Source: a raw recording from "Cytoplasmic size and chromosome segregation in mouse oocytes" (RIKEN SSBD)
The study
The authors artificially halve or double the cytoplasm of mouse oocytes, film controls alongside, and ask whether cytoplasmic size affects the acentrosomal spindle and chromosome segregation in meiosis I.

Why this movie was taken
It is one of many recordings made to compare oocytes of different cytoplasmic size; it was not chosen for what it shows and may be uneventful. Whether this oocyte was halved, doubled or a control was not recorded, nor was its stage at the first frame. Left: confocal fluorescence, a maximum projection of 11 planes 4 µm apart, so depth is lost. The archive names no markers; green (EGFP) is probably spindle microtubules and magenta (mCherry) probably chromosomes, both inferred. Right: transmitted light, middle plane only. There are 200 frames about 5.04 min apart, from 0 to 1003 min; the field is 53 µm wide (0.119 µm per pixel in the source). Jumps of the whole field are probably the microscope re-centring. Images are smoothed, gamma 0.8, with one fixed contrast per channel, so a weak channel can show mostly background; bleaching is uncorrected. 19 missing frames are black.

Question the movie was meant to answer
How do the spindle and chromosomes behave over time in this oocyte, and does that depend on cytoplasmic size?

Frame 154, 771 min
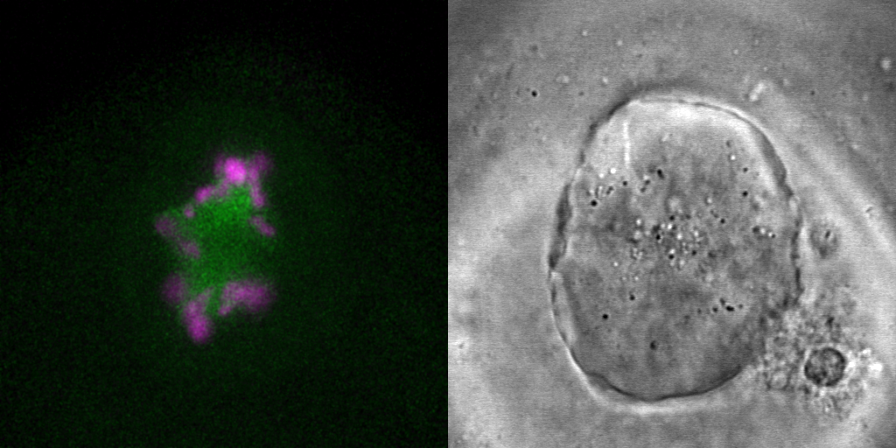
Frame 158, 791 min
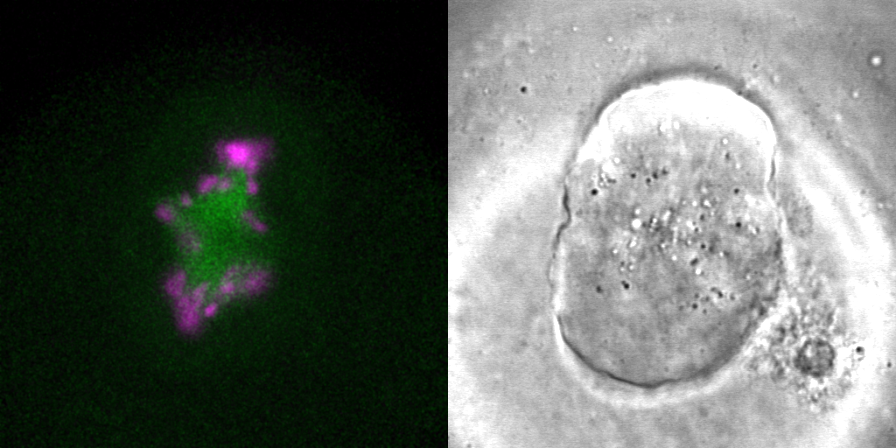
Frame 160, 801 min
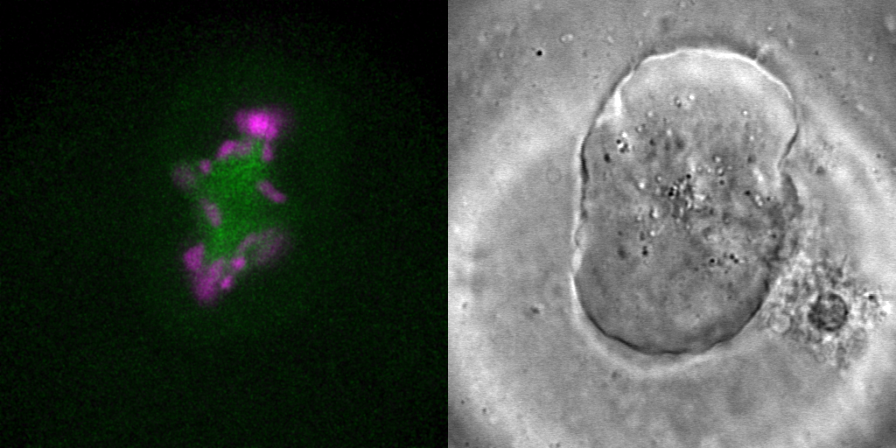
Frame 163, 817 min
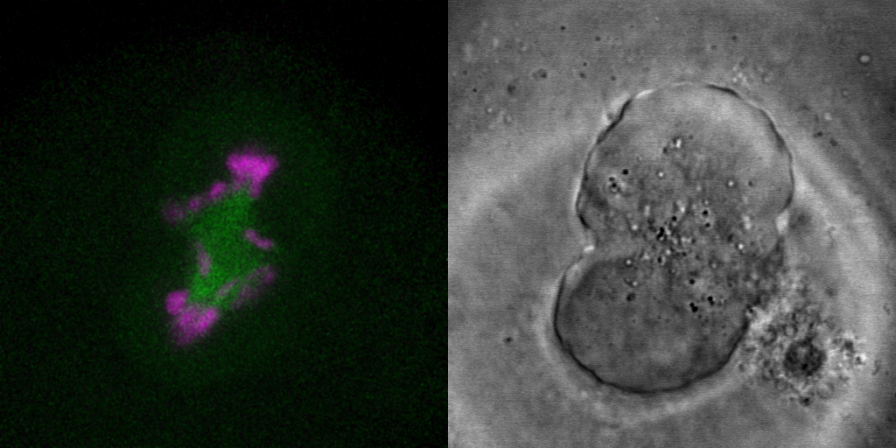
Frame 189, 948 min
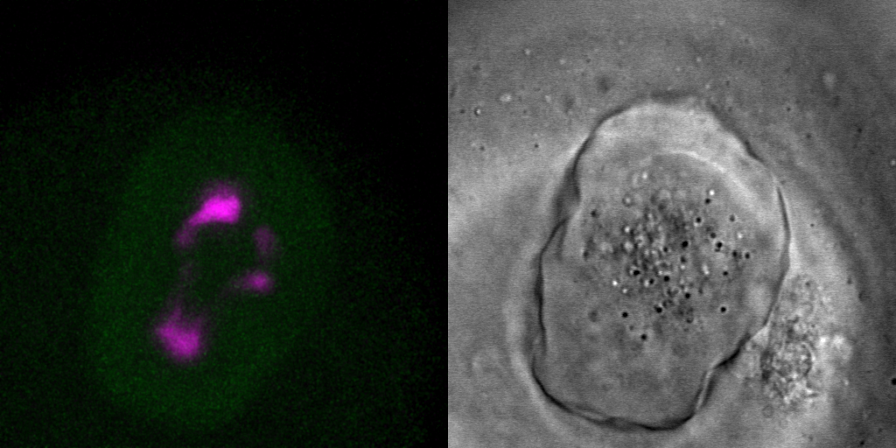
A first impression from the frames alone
Polar body makes a late, slow attempt at division with scattered chromosomes, then its furrow regresses. Seen: after hours in a prolonged meiosis II-like state, chromosome groups part slowly from about 756 min, notches appear on both flanks by 817 min, and the neck narrows to about 14 µm by 882 min around a microtubule bundle. The bundle dims from about 902 min, the furrow relaxes into one cell by 927 min, and microtubules are gone at 948 min. Known: first polar bodies usually degenerate or stay arrested, although division of a polar body is reported. Inference: gradual loss of arrest (slippage or declining Emi2 or cyclin B) rather than a sharp anaphase. The oocyte's state then is unknown, so activation of the whole egg is possible.

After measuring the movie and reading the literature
Polar body starts to divide, then reverts
In one movie, an unusually large first polar body (the small cell a mouse egg discards) drew its two chromosome groups slightly further apart and pinched in at the middle about seven hours after it began to form, then lost its spindle and became a single cell again.

In one polar body of one movie, the observation holds; its cause is untested. There is no cyclin, securin or viability signal, sisters cannot be resolved, and the egg's own chromosomes fade from view by about 770 min.

After anaphase I at about 373 min, one chromosome set ends in a round cell about 34 µm across lying over the oocyte, very probably an enlarged first polar body. It builds a spindle but never a plate. By about 680 min its chromosomes are already in two opposed groups, so the reader's 'parting from 756 min' is a second, further separation.

Between 781 and 801 min three things depart from their earlier steady level: the waist narrows, the groups move apart and the spindle starts to lose signal. Their order cannot be told at this resolution. The waist falls from 27.7 to about 15.5 µm at 877-882 min, lies nearly at right angles to the chromosome axis and divides chromatin about 60:40. It has reopened to about 25 µm by 953 min, when no spindle signal remains. Group separation rises from 12.3 to 17.5 µm and falls back. The same measure finds anaphase I as a 14-16 µm jump in 10-15 min in two movies. Diffuse green in the cell doubles its excess over the surround, so microtubule loss is neither bleaching nor a burst membrane.

The best reading is a slow M-phase exit with failed cytokinesis (about 0.7). Against it stand the small separation, the absence of nuclei to 1003 min and the lack of a preceding plate. Degeneration is the main rival (about 0.2); a sealed membrane does not make the cell healthy. Half the spindle signal was gone at the narrowest point, so midzone loss may explain regression; trapped chromatin is less well supported, with about 1% at the waist.

None of three other movies shows a furrow. Two are too short or lose the polar body. The third, L6, is followed long enough but partly cropped: its polar body clumps chromatin and keeps microtubules, while its egg stays in metaphase II. That counts against a general rule.

Tilt could contribute to the separation, because fluorescence is projected; the furrow is seen in a single transmitted plane.

The readable abstract does not mention this and the full paper was not found. The nearest opened source reviews spontaneous oocyte activation with protrusion but incomplete extrusion in rat; furrow regression is known in mouse meiosis I. What is left as new is the time course in a first polar body. Two likely sources could not be opened.

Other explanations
1. Degeneration or energy failure with spindle collapse and cortical contraction (about 0.2). For: first polar bodies usually degenerate, granules gather, chromatin compacts, no nuclei form, debris lies alongside, and L6's polar body also clumps its chromatin. Against: the waist is across the spindle axis, and diffuse green is retained, so no gross leak up to 1003 min. This excludes membrane rupture, not a dying cell.
2. Whole-egg activation, with the polar body following (0.07; overlaps with the main explanation). The egg's chromosomes fade from the corner by about 685-770 min, so not excluded.
3. Projection or tilt artefact (0.03): see tried_and_rejected.
4. Squeezing by debris or zona (0.03): debris touches one flank, both flanks notch; does not by itself explain spindle loss.

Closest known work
Nearest opened: PMC7982476 (passages), a review of spontaneous oocyte activation. Same: in rat an incomplete exit, where a second polar body may only protrude. Differs: the oocyte, not the polar body; it ends in a metaphase III-like state with small spindles, whereas here microtubules vanish.
PMC3256179 (passages). Same: cleavage furrow regression in mouse oocytes (7.5% of controls). Differs: meiosis I of the whole oocyte.
PMC4074394 (passages). Same: large polar bodies able to go on; in 2-cell-like MII oocytes each half extrudes a second polar body and begins cleavage. Differs: DMSO and sperm injection.
PMC5430445 (passages): first polar body degradation timed after activation; no failed division in the passages read.
PMC3179692 (passages): polar bodies 'designed for apoptosis'.
Not openable: PMC38930, Mos/MAPK and first polar body size and degradation; PMC3389194, spontaneous activation in mouse.
Left as new: a time course of a first polar body that, in a study without sperm, furrows and regresses; one cell.

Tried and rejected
Projection: the fluorescence is a projection, so tilt could produce part of the 5 µm change in separation and the depth of strands relative to the furrow is unknown. Total chromatin signal shows no lasting step (roughly 380-560), but this cannot exclude tilt. The furrow is from a single transmitted plane, not the projection; a focus shift could change its apparent width, but not readily create and remove a two-sided waist over 150 min.
Bleaching: rejected; diffuse green rises while the spindle goes.
Excerpting or missing frames: frames 168 and 170 are missing but do not cover the reversal. A brightness rise at 781-791 min affects all channels, so onsets around then are good to about 20 min only.
Outline error: the first tracker caught debris and off-centre waists; restricting to central waists and three settings gave the same minimum. The waist angle before 771 min is meaningless, as there is no waist.
Chromatin bridges as the sole cause of regression: weakened by the 1% at the waist.
Counting chromosomes or sisters: not possible.

